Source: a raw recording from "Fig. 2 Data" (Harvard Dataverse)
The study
The project concerns how long fluorescent proteins take to mature in living cells. In this experiment (2014-02-16), live bacteria (E. coli, inferred) grow in tracks 100 µm long and 1.2 µm deep in an agarose microfluidic chip with flow gutters at the ends (layout inferred). Three strains share the chip: mut1 and mut2 (inferred GFPmut1 and GFPmut2) and MG (inferred non-fluorescent parent).

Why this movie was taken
It is one of 20 tracks the authors cropped from 5 fields, a raw recording not chosen for any event. Strain mut1; promoter not recorded. M9-based medium, logged temperature 34.5 (°C inferred), 40x objective. Top: phase contrast, cells dark. Bottom: same place and time, GFP channel, including autofluorescence. One frame every 3 min (minutes inferred), 195 frames, 0 to 582 min; 0.099 µm per pixel (inferred). No stimulus or medium switch is recorded. Fluorescence is smoothed and background-subtracted per frame; contrast is fixed, bleaching uncorrected, and uneven glow may remain. Loose cells outside the track may be another strain.

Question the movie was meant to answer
The record states none for this movie; it allows one to ask how cells in the track grow, divide and move, and whether their GFP signal differs between cells or over time.

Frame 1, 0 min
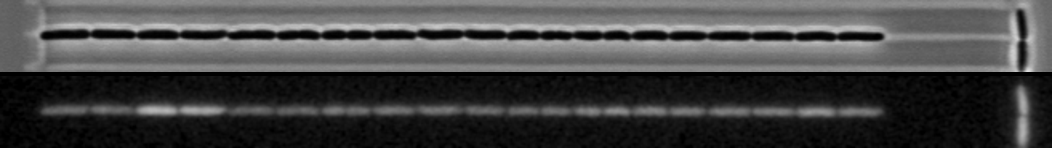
These are living rod-shaped bacteria, inferred to be E. coli, lined up in a narrow agarose track where medium from the end gutters, and probably through the gel, feeds them. Each rod elongates by inserting new wall along its sides, then the FtsZ-guided division machinery builds a septum at midcell. Confined to one line, growing cells must push their neighbours toward free space or an exit.

GFPmut1 becomes fluorescent only after it folds and its chromophore forms, a step that needs oxygen. In growing E. coli, mature GFP is usually stable, so brightness reflects synthesis and maturation against dilution by growth, with the protein shared between daughters at division. The recording can test whether growth, movement and GFP level differ between cells or over time.

At the start, about twenty cells sit end to end, roughly 2.5–5 µm long, consistent with an unsynchronised, dividing population. They fill most of the track, leaving room to expand toward the gutter where loose cells lie crosswise. All carry signal, but two neighbours near the opposite end are clearly brighter; they may be sisters that inherited similar GFP pools. The loose cells glow too, which argues against their being the non-fluorescent parent, though their strain is uncertain. One frame cannot yet show growth.

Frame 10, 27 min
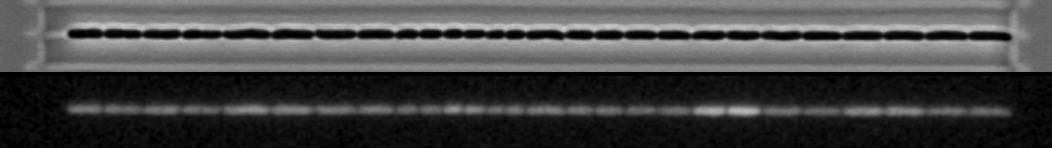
The cells are growing fast and pushing each other out in both directions, so the track behaves as a continuously emptying culture. Three cells that sat at the free end became six, occupying almost twice the length, which suggests a doubling time near 30 min. That end advanced into the empty stretch and reached the exit by about 24 min. Meanwhile, cells were already leaving at the opposite end, so growth was not directed only into the free space. The originally bright pair moved to that exit and divided, and its descendants were gone by 18 min. The loose cells disappeared between 15 and 18 min, probably washed away by gutter flow.

The bright pair now visible is a different lineage: sisters from one cell that was not conspicuous at the start and divided between about 9 and 12 min. Their GFP per length rises roughly 1.4-fold from 12 to 27 min while they lengthen about 1.3-fold. Since growth dilutes stable GFP, this shared rise probably reflects a temporary increase in synthesis, with recently made protein also maturing.

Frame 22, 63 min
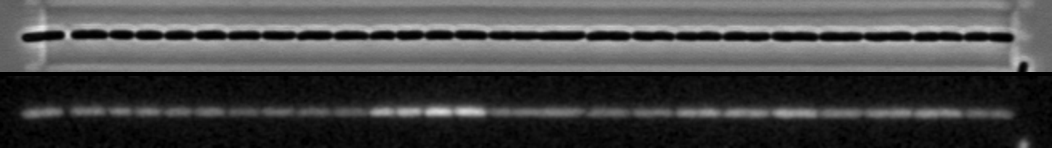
The descendants of the bright sisters now grow more slowly than their neighbours, so reduced dilution may help keep their GFP high, alongside the synthesis increase I proposed earlier. The sisters had become four by about 45 min, and all four stay brighter than the rest, as expected if they share a stable pool. From 45 to 63 min this quartet lengthens about 1.3-fold, while the cells beyond it lengthen about 1.5-fold. That implies doubling in roughly 45 versus 31 min. Slow growth could be a cost of high expression or a separate cause of it.

Five of the six neighbours on that side divided between 36 and 45 min, but one cell still looks joined across a shallow waist at about 9 µm, suggesting delayed separation. Growth can also push a cell out at that end: the outermost of three dim cells there is lost between 39 and 42 min, and a short gap opens at the mouth. No cell has left there since, so that side's growth carries the quartet toward the opposite exit, where end cells protrude and leave intermittently.

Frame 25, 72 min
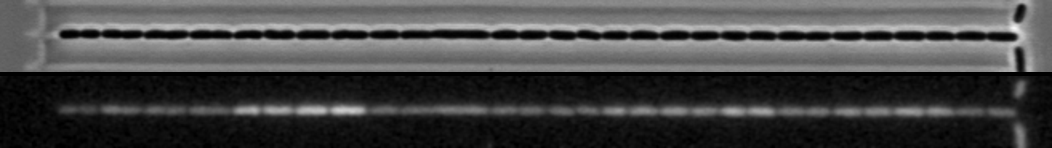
The faster-growing side of the line is driving the whole file outward, and its cells are going through another round of division. Beyond the bright quartet and its long neighbour, about nine rods, many waisted at 63 min, are now about eighteen. This near-synchronous wave comes roughly 33 min after the last, matching their measured doubling time of about 30 min. The quartet remains four cells, lengthening 1.15-fold against 1.23-fold beyond it (doubling near 46 min), which strengthens the case that slower growth helps retain its GFP.

The long cell has released a short, roughly 2.5 µm cell on the quartet's side, leaving about 8 µm still joined. A slight GFP step within that remainder hints at another septum, since GFP would quickly even out through continuous cytoplasm. Its normal growth points to late separation, not arrested growth.

No cells leave on the fast-growing side, so the gutter cells there came from elsewhere. Six leave at the opposite exit, as the quartet is carried about 13 µm toward it.

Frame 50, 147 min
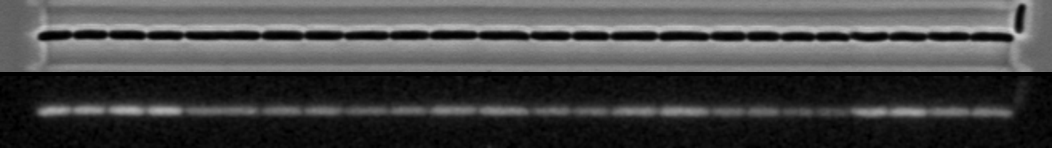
The file keeps growing exponentially while one end stays nearly anchored, so the other exit carries away almost all the surplus cells. The anchored end loses one outermost cell between 72 and 75 min, then none through 147 min. From 123 to 147 min, the two cells there become four, and the line beyond them expands about 1.3-fold per 12 min, a doubling time near 30 min. Another division wave around 135 min, roughly half an hour after the one at 96–108 min, shows that synchrony persists.

The first bright quartet divided by 84 min into eight cells only about 2 µm long, still growing slowly, and left by 93 min. Slow growers usually divide smaller. The unseparated long cell followed: it apparently released another short cell, but about 12 µm remained joined as it protruded, so growth outpaced separation.

A bright pair at 123 min became the four bright cells now at the exit, doubling in about 31 min like their neighbours. High GFP therefore does not require slow growth, weakening my earlier link; a past burst of synthesis, shared through inheritance, probably explains this lineage.

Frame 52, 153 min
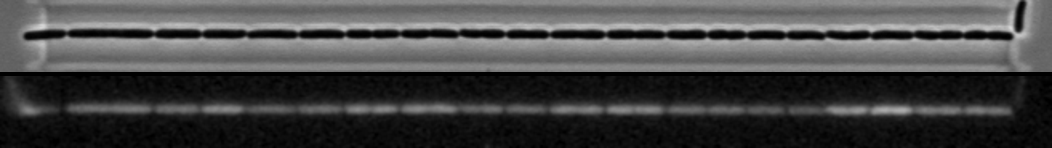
The file is between division waves, so elongation rather than division is driving the outflow. The stretch from the unseparated long cell to the anchored end loses no cell in 6 min and lengthens about 1.14-fold, from about 82 to 93 µm, a doubling time near 31 min. Because each cell's growth adds to the push, speed builds with distance from the anchor, reaching nearly 2 µm/min at the exit. Two of the four bright exit cells are gone by 150 min and a third by 153 min. The last now protrudes; its smeared GFP probably means that it moved in the gutter flow during exposure, not that it lost protein.

The long cell, now about 8 µm, keeps growing but remains joined. The next wave is just beginning: one 5 µm cell in mid-file and the outermost anchored cell already show clear midcell notches, and several other 5 µm cells look waisted. The bright pair near the anchored end lengthens about 1.1-fold, much like its dim neighbours, again separating GFP level from growth rate.

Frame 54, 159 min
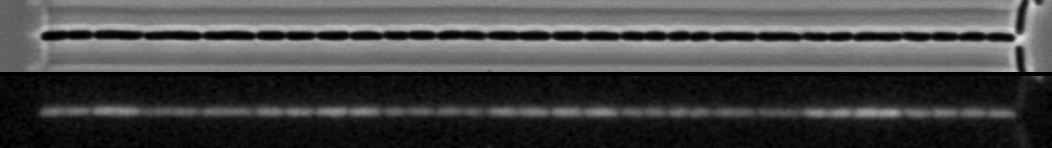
Septation now joins elongation as the file enters its next division wave. The cells beyond the former long cell lengthen from about 85 to 96 µm in 6 min (doubling in roughly 33 min), and none is lost. Many of the waists seen at 153 min have deepened, and some cells, including the two at the anchored end, now show matching midcell dips in GFP. Closing septa probably leave less fluorescent cytoplasm there. This fits the roughly half-hourly rhythm since the 135 min wave, although full separation is not resolved.

Growth has expelled the last bright exit cell and then the long cell. At 156 min the long cell was still joined, about 8.5 µm, with half of it in the gutter; by 159 min it had gone. It left before visibly separating in the track, so its late separation never stopped its growth or blocked the outflow.

A second loose cell arrived by 156 min at the anchored mouth. Since the file lost no cells there, it came from elsewhere. Both loose cells glow only about as much as cells in a track of the non-fluorescent parent, several-fold below this file, so they are probably that strain, carried in by the gutter flow.

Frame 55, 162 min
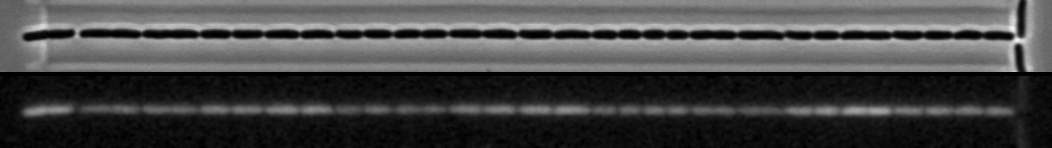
The division wave is now finishing across the file while elongation keeps driving cells out. Many of the waisted 5–6 µm cells now look like pairs of 2.5–3 µm rods with clear notches between them, including the two at the anchored end, which read as four. Septum closure has probably isolated many of these daughters, although phase contrast cannot show when their cytoplasm separates. Elongation has not paused for septation: everything behind the current exit cell has lengthened about 1.07-fold in 3 min, a doubling time near 30 min.

That growth carried the file about 6 µm outward at the exit, about 2 µm/min. The septating pair that led the line is gone, and the brighter cell behind it now protrudes about 2 µm into the gutter. Its slight midcell GFP dip suggests its own septum is closing. It tilts, and a gap has opened behind it, so gutter flow is probably starting to pull it away, adding to the push from behind.

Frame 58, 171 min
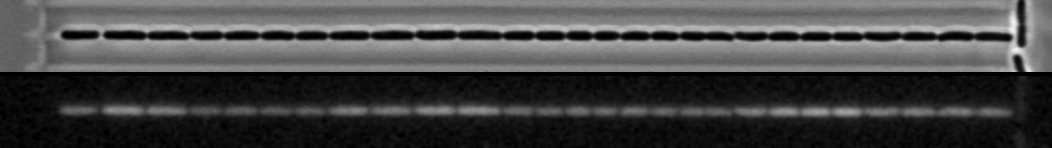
The file has moved from septation back into elongation, while growth and gutter flow together empty the exit. The last 5 µm cells of the wave split by 165 min, except one that stays joined. From the two brighter cells leading the track's interior back to the anchored end, the file lengthens about 1.2-fold in 9 min, a doubling time near 32 min. The daughters of the last wave now measure about 2.5–4 µm, and none is lost from the anchored end.

Seven daughters leave at the exit: three in pairs by 165, 168 and 171 min, plus one more whose likely sister stays behind. That split shows the two had truly separated. Pushing alone should have left the departed one partly inside, so its loss, and the empty mouth ahead of its sister, support flow pulling cells out.

GFP runs in blocks of about four or eight similar neighbours, probably relatives sharing an inherited pool. Brightness shows no clear drop despite 1.2-fold growth, suggesting that synthesis and maturation roughly offset dilution.

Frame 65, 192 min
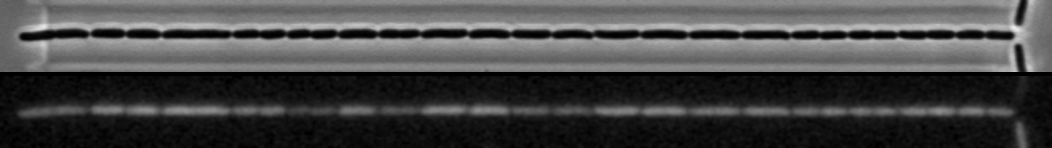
The file has completed most of another elongation phase and entered its next division wave, about 30 min after the last. The cells that stay in the track from 171 to 192 min, reaching back to the anchored end, lengthen about 1.55-fold, a doubling time near 33 min. Eight cells ahead of them have left, and a joined cell, bent near its middle, now protrudes.

Septation looks staggered by cell size. Three of the four cells at the anchored end, which began at about 3.3 µm, now show clear midcell notches at 5–5.5 µm. Six cells in mid-file began near 2.6 µm, grew at a similar rate, and remain unsplit at about 4 µm. This fits the size-linked division known in *E. coli*, although one cell is still joined at 6.5 µm.

GFP now alternates sharply in mid-file because sisters have diverged. At 171 min sister pairs there matched within about 10%; by 192 min one of a pair holds nearly twice the GFP per length of the other, although both lengthened about 1.5–1.7-fold. In the dimming sisters the fall matches dilution alone, so they probably added little mature GFP, while their sisters kept making it. Similar growth on both sides leaves unequal synthesis or maturation as the likelier cause.

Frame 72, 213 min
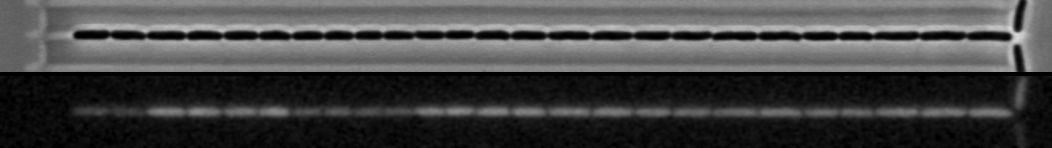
The file has finished its division wave and is elongating again, with daughters inheriting their mothers' GFP levels. Of the six mid-file cells unsplit at 192 min, about half have divided by 204 min and nearly all by 210 min, at roughly 4.5–5 µm, so alternating bright and dim cells become runs of two or four similar relatives. Dim runs stay dim beside bright ones growing at similar rates, so local growth conditions cannot easily explain the contrast. Cells born shorter divided shorter; each group added about 2 µm, fitting the "adder" rule known in *E. coli* [PMC4672070]. One bright cell was still joined at about 5 µm before leaving.

The lineages retained from 192 min lengthen about 1.55-fold, doubling in roughly 33 min. The joined cell and nine units ahead of the retained lineages leave.

The anchored end yields again, as it did earlier. At 198 min its end cell protrudes about 1.7 µm between the loose cells, and by 201 min it is gone. Growth pressure can therefore push cells out there too, probably when resistance toward the main exit briefly exceeds that at this mouth.

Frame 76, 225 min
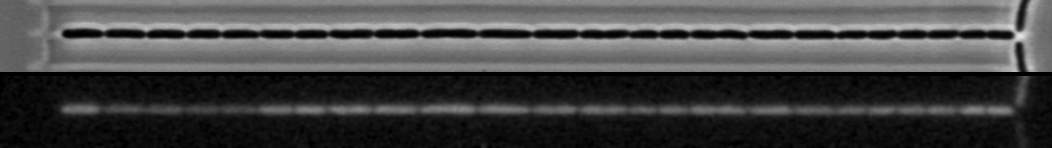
The file is moving from elongation into its next division wave, led by the anchored end. The three cells there gain clear midcell notches between 219 and 225 min, at about 5 µm, and now read as six. They last split around 192 min, so their cycle is still about 30 min. Mid-file cells are staggered. Some have become clear pairs, while a waisted bright cell remains joined at about 5.3 µm and the four dim cells near the exit are unsplit at about 3.7 µm, fitting size-linked division.

The 20 lineages retained from 213 min lengthen about 1.27-fold, doubling in roughly 35 min. Growth is directed entirely toward the main exit: five cells leave there and none at the anchored end. Two go between 219 and 222 min, although pushing alone should have left the second half inside, again suggesting flow pulls.

The dim four lengthen about 1.28-fold, like their bright neighbours, so their low GFP probably reflects inheritance and weaker synthesis rather than faster dilution.

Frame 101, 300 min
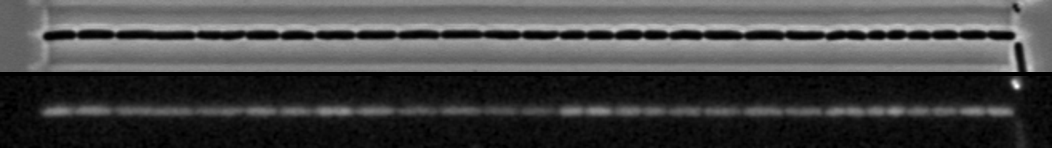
The anchored end is acting as the file's founder pool, with growth steadily replacing everything nearer the exit. Its four end cells at 225 min became sixteen by 300 min, stretching from about 11 to 43 µm with no visible loss there. About seven or eight cells at 225 min account for the whole current file of about 28.

Division at the anchor came between 249 and 264 min and again between 288 and 300 min. These end families double in about 38 min while the whole file doubles in about 33 min, as before, so growth differs between lineages. Two mid-file lineages separate late: from about 240 min each elongates past 7 µm before splitting, one stays joined at nearly 10 µm, yet both double in under 30 min.

One mid-file cell brightened about 1.5-fold between 231 and 249 min while elongating, and by 252 min its two daughters were equally bright. They stayed so to 264 min while growing about 1.36-fold from 249 min, like the file, so synthesis or maturation probably outran dilution. One sister remained at the exit at 276 min and was gone by 279 min, so bright lineages are lost by position.

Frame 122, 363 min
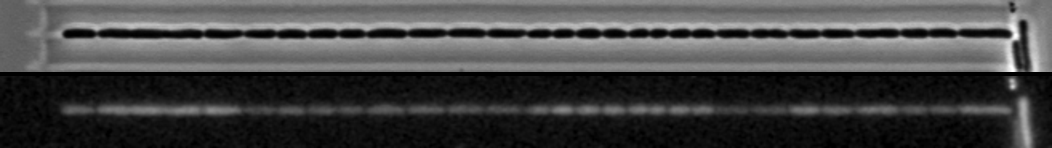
The file keeps renewing itself from the anchored end, doubling in about 36 min, but lineages within it now grow at different rates. The four end cells at 300 min divided mostly between 321 and 342 min, doubling in about 37 min. One daughter protruded from that mouth at 330 min and was gone by 333 min, so the end again leaks. The brighter quartet beside them became eight only between about 345 and 360 min, still about 2 µm long, doubling in roughly 50 min. Here slow growth may help retain GFP.

A different lineage shows this is not a rule: one cell unsplit at about 5.5 µm at 321 min reached 8.5 µm by 342 min, then released a short cell near 354 min. The now-bright family spans about 14 µm, most of it still joined, yet doubles in about 32 min. Its delayed separation again spares growth, and its GFP synthesis probably outpaces dilution.

Two loose cells now lie side by side at the anchored mouth, one bright and one nearly dark, suggesting that different strains share the gutter.

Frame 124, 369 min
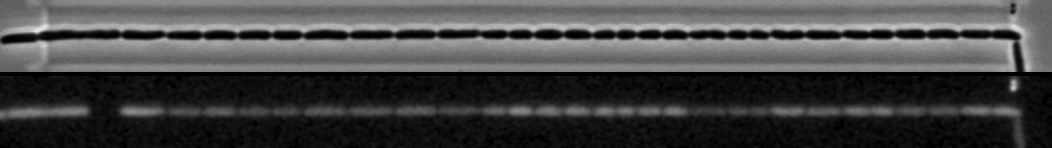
The bright, slow-separating family is finally dividing as growth carries it out. By 366 min the exit-side cell ahead of it is gone, and a notch sets off a roughly 3 µm daughter from the family's joined stretch, leaving about 7.5 µm still waisted. By 369 min that daughter lies in the gutter, with the waisted remainder across the exit. The GFP ends about 3 µm short of that remainder's inner end in phase contrast. It probably slid outward between the two exposures, pulled by flow; sudden GFP loss from an intact-looking half is less likely.

The dim cells and everything behind them lengthen from about 72 to 80 µm, doubling in roughly 40 min, while the bright family still grows faster. At the anchored end, a 5 µm cell gains a midcell notch and matching GFP dip, about a cycle after the 321–342 min divisions, and its outer half now protrudes slightly. The bright loose cell has left; its companion glows faintly, so it was dim rather than dark.

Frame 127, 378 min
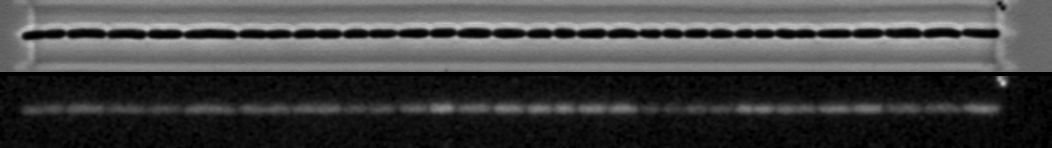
Growth is now expelling cells at both ends, and gutter flow removes those that reach an exit. By 372 min the waisted bright remainder has GFP along its full inner part again, supporting an outward slide rather than protein loss. It is gone by 375 min. The family's last bright cell then shows its GFP about 2 µm farther out than its phase outline, consistent with another cell caught sliding away, and it has left by 378 min.

From 369 to 372 min the file expands both ways around a nearly stationary middle. This pushes the notched outer daughter about 2 µm farther out at the anchored end. It has gone by 375 min while its sister stays, showing that they had separated. That end then holds still, and expansion again goes toward the main exit.

The retained lineages lengthen from about 77 to 92 µm, doubling in roughly 36 min. The brighter eight in mid-file lengthen about 1.16-fold against 1.19-fold overall, too close to show continued slow growth, yet remain bright, so synthesis probably offsets dilution.

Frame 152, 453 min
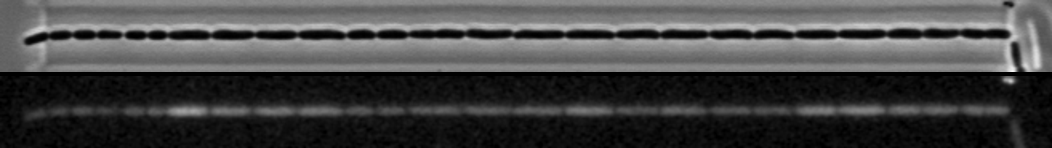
The file keeps renewing itself from its anchored end, now doubling in about 34 min, and roughly eight of the 378 min cells account for everything in the track. The bright mid-file lineages are gone by 441 min, lost by position. The anchored end leaks repeatedly: its bright outermost cell, protruding as a waisted pair, goes between 396 and 399 min, and single cells follow between 405 and 408 min and between 432 and 435 min.

Four dim cells beside those bright ones divided between 402 and 429 min into eight that were still dim. One branch faded further: its four cells reach the autofluorescence level of the non-fluorescent parent by 447 min, while cousins stay about twice as bright. That branch lengthened about 2.7-fold from 405 min, doubling in about 30 min, and its fall needs no more than dilution with little or no new GFP. Silent expression, or loss of a plasmid if one carries the gene, could explain it. Most dim cells have now left; the last, about 2 µm long, occupy the exit.

Conversely, two likely sisters were similarly bright at 429 min, but one is now clearly brighter although both lengthened about 1.3-fold since 441 min. Unequal synthesis or maturation after division probably separated them.

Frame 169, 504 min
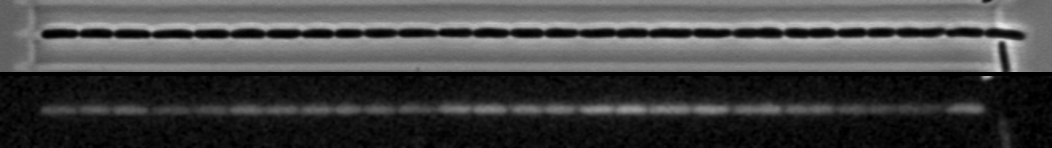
The file has returned to its faster early growth: retained lineages lengthen about threefold in 51 min, a doubling time near 31 min, so the earlier slowing to about 36 min was reversible. Its cause remains unclear, since no medium change is recorded.

Two neighbouring bright cells become eight. One delays separation, remaining joined at about 8.5 µm at 480 min before splitting by 483 min, yet lengthens as fast as its neighbour. Its daughters then divide by 504 min, showing that late septation stops neither growth nor the next division. This family stays bright through a roughly 3.3-fold expansion while dim cells beside it grow similarly, so it must have kept making and maturing GFP; inheritance alone would have left it far dimmer.

The anchored end leaks again. Its outermost daughter is lost between 456 and 459 min, and at 504 min another protrudes in phase contrast but is missing from GFP. Its equally bright sister remains, so it probably left between the two exposures.

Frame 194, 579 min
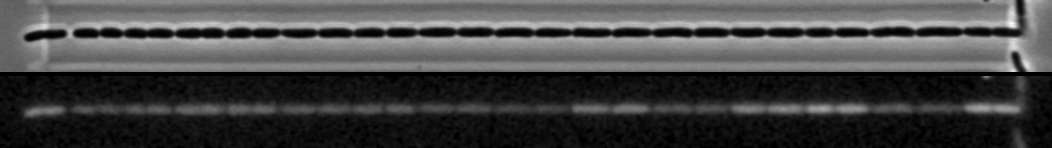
GFP level switches within lineages whose growth stays steady. One dim cell two places in from the anchored end's bright founder at 504 min brightens by 516 min, becomes two by 525 min and four by 567 min. GFP per length doubles by about 525 min and stays high while the family expands from about 2.8 to 14 µm, doubling in roughly 33 min. Synthesis and maturation must therefore have risen and then kept pace with dilution.

Sisters diverge too. Two short cells born dim by 540 min match until about 549 min. One then brightens roughly threefold by 567 min, while the other stays dim, although both lengthened about 1.3-fold after 555 min. A second pair nearby also diverges, from similar levels at 534 min to nearly twofold apart by 549 min. Unequal expression therefore arises within one cycle after division.

The anchor keeps leaking: the bright founder's family fades as it grows and leaves cell by cell between 540 and 558 min. The dim sister, divided by then, leaves by 573 min, making the bright one, now apparently a pair, the end lineage. About seven cells from 504 min account for the present file, so position decides which GFP levels persist.

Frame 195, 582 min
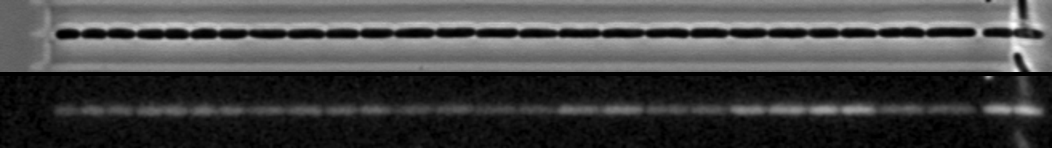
The file is expanding toward both mouths around a nearly stationary bright quartet, so the end called the anchor is not fixed here. Cells from the third place at the main exit through the quartet lengthen about 1.07-fold in 3 min, a doubling time near 30 min. At the main exit the protruding cell and the one behind it have left. Growth alone should have left the second lying across the mouth, so flow probably pulled it free.

At the other end, the bright pair shifts about 2 µm outward past the loose cells and its outer half tilts into the gutter. A gap of about 0.6 µm opens between the pair and its dim neighbour, so pushing is not the whole cause; flow, or drag from the loose cells, may be pulling too. The pair keeps its midcell GFP dip and moves as a unit, so it may still be joined. GFP blocks are unchanged, as expected for a stable protein over a tenth of a cycle.

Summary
These rod-shaped bacteria, inferred to be *E. coli*, form a self-renewing file: every cell elongates, septa split it, and the summed growth pushes neighbours out of the track. About twenty cells filled most of the track at 0 min and reached the free exit by about 24 min, though cells were already leaving at the opposite end. From then on, the latter was the main exit, with gutter flow probably pulling away protruding cells. The file doubled in about 32–33 min until roughly 315 min, about 37 min from 315 to 390 min, then 31–34 min. Early division waves were nearly synchronous and about 30 min apart (36–45, 63–72, 96–108, 126–141, 153–165 min), then staggered. The "anchored" end kept its cells for long periods but leaked single cells from about 42 min onward (also 72–75, 198–201, 330–333 min), more often after 372 min, and by 582 min the file was expanding both ways. Cells near that end repeatedly founded the whole file; about seven from 504 min account for the final one. GFP persisted in family blocks, but some lineages changed level.

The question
The movie answers this partly. Growth, division and displacement are clear: the file stays full while its cells are replaced, and speed increases toward the main exit. GFP clearly differs between cells: sisters that matched at 171 min differ nearly twofold by 192 min, become bright and dim family runs by 213 min, and blocks remain at 582 min. It also changes within lineages (231–264, 504–579 min). Nearly all cells glow well above the non-fluorescent parent strain in its own track, but one dim branch fell to that level by 447 min. Bright and dim families often grow alike, so dilution alone cannot explain the contrast. The movie cannot separate synthesis from maturation, so it gives no maturation time. Uncorrected bleaching and per-frame background subtraction make absolute long-term trends unreliable, and the unrecorded promoter leaves the cause of the differences open.

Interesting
First, GFP can switch and then persist. A dim cell brightened from 504 to 525 min and founded four bright cells by 567 min, and sisters diverged two- to threefold within a cycle (171–192, 534–567 min). Confidence is high for the change, low for its cause: bursty transcription or, if GFP is plasmid-borne, copy number, which does make GFP heterogeneous in *E. coli* carrying a multicopy GFPmut2 plasmid [PMC10960800]. Compare chromosomal and plasmid reporters with a second colour, and follow maturation after blocking translation.

Second, some lineages separate late yet keep growing (63–159, 237–282, 321–369 min); one that split at 480–483 min had divided again by 504 min. Confidence is high for delayed visible separation, low for where it stalls. FtsZ and membrane labels, plus photobleaching across the waist, would distinguish late constriction from late wall splitting.

Third, growth slowed modestly around 315–390 min, then recovered. Two other tracks in the same field doubled in about 29–32 min at that time, so a field-wide temperature or medium drift is unlikely, and a local cause or slow-growing lineages fit better. Confidence is moderate, since all tracks drift by several minutes and lineages within this one differ.

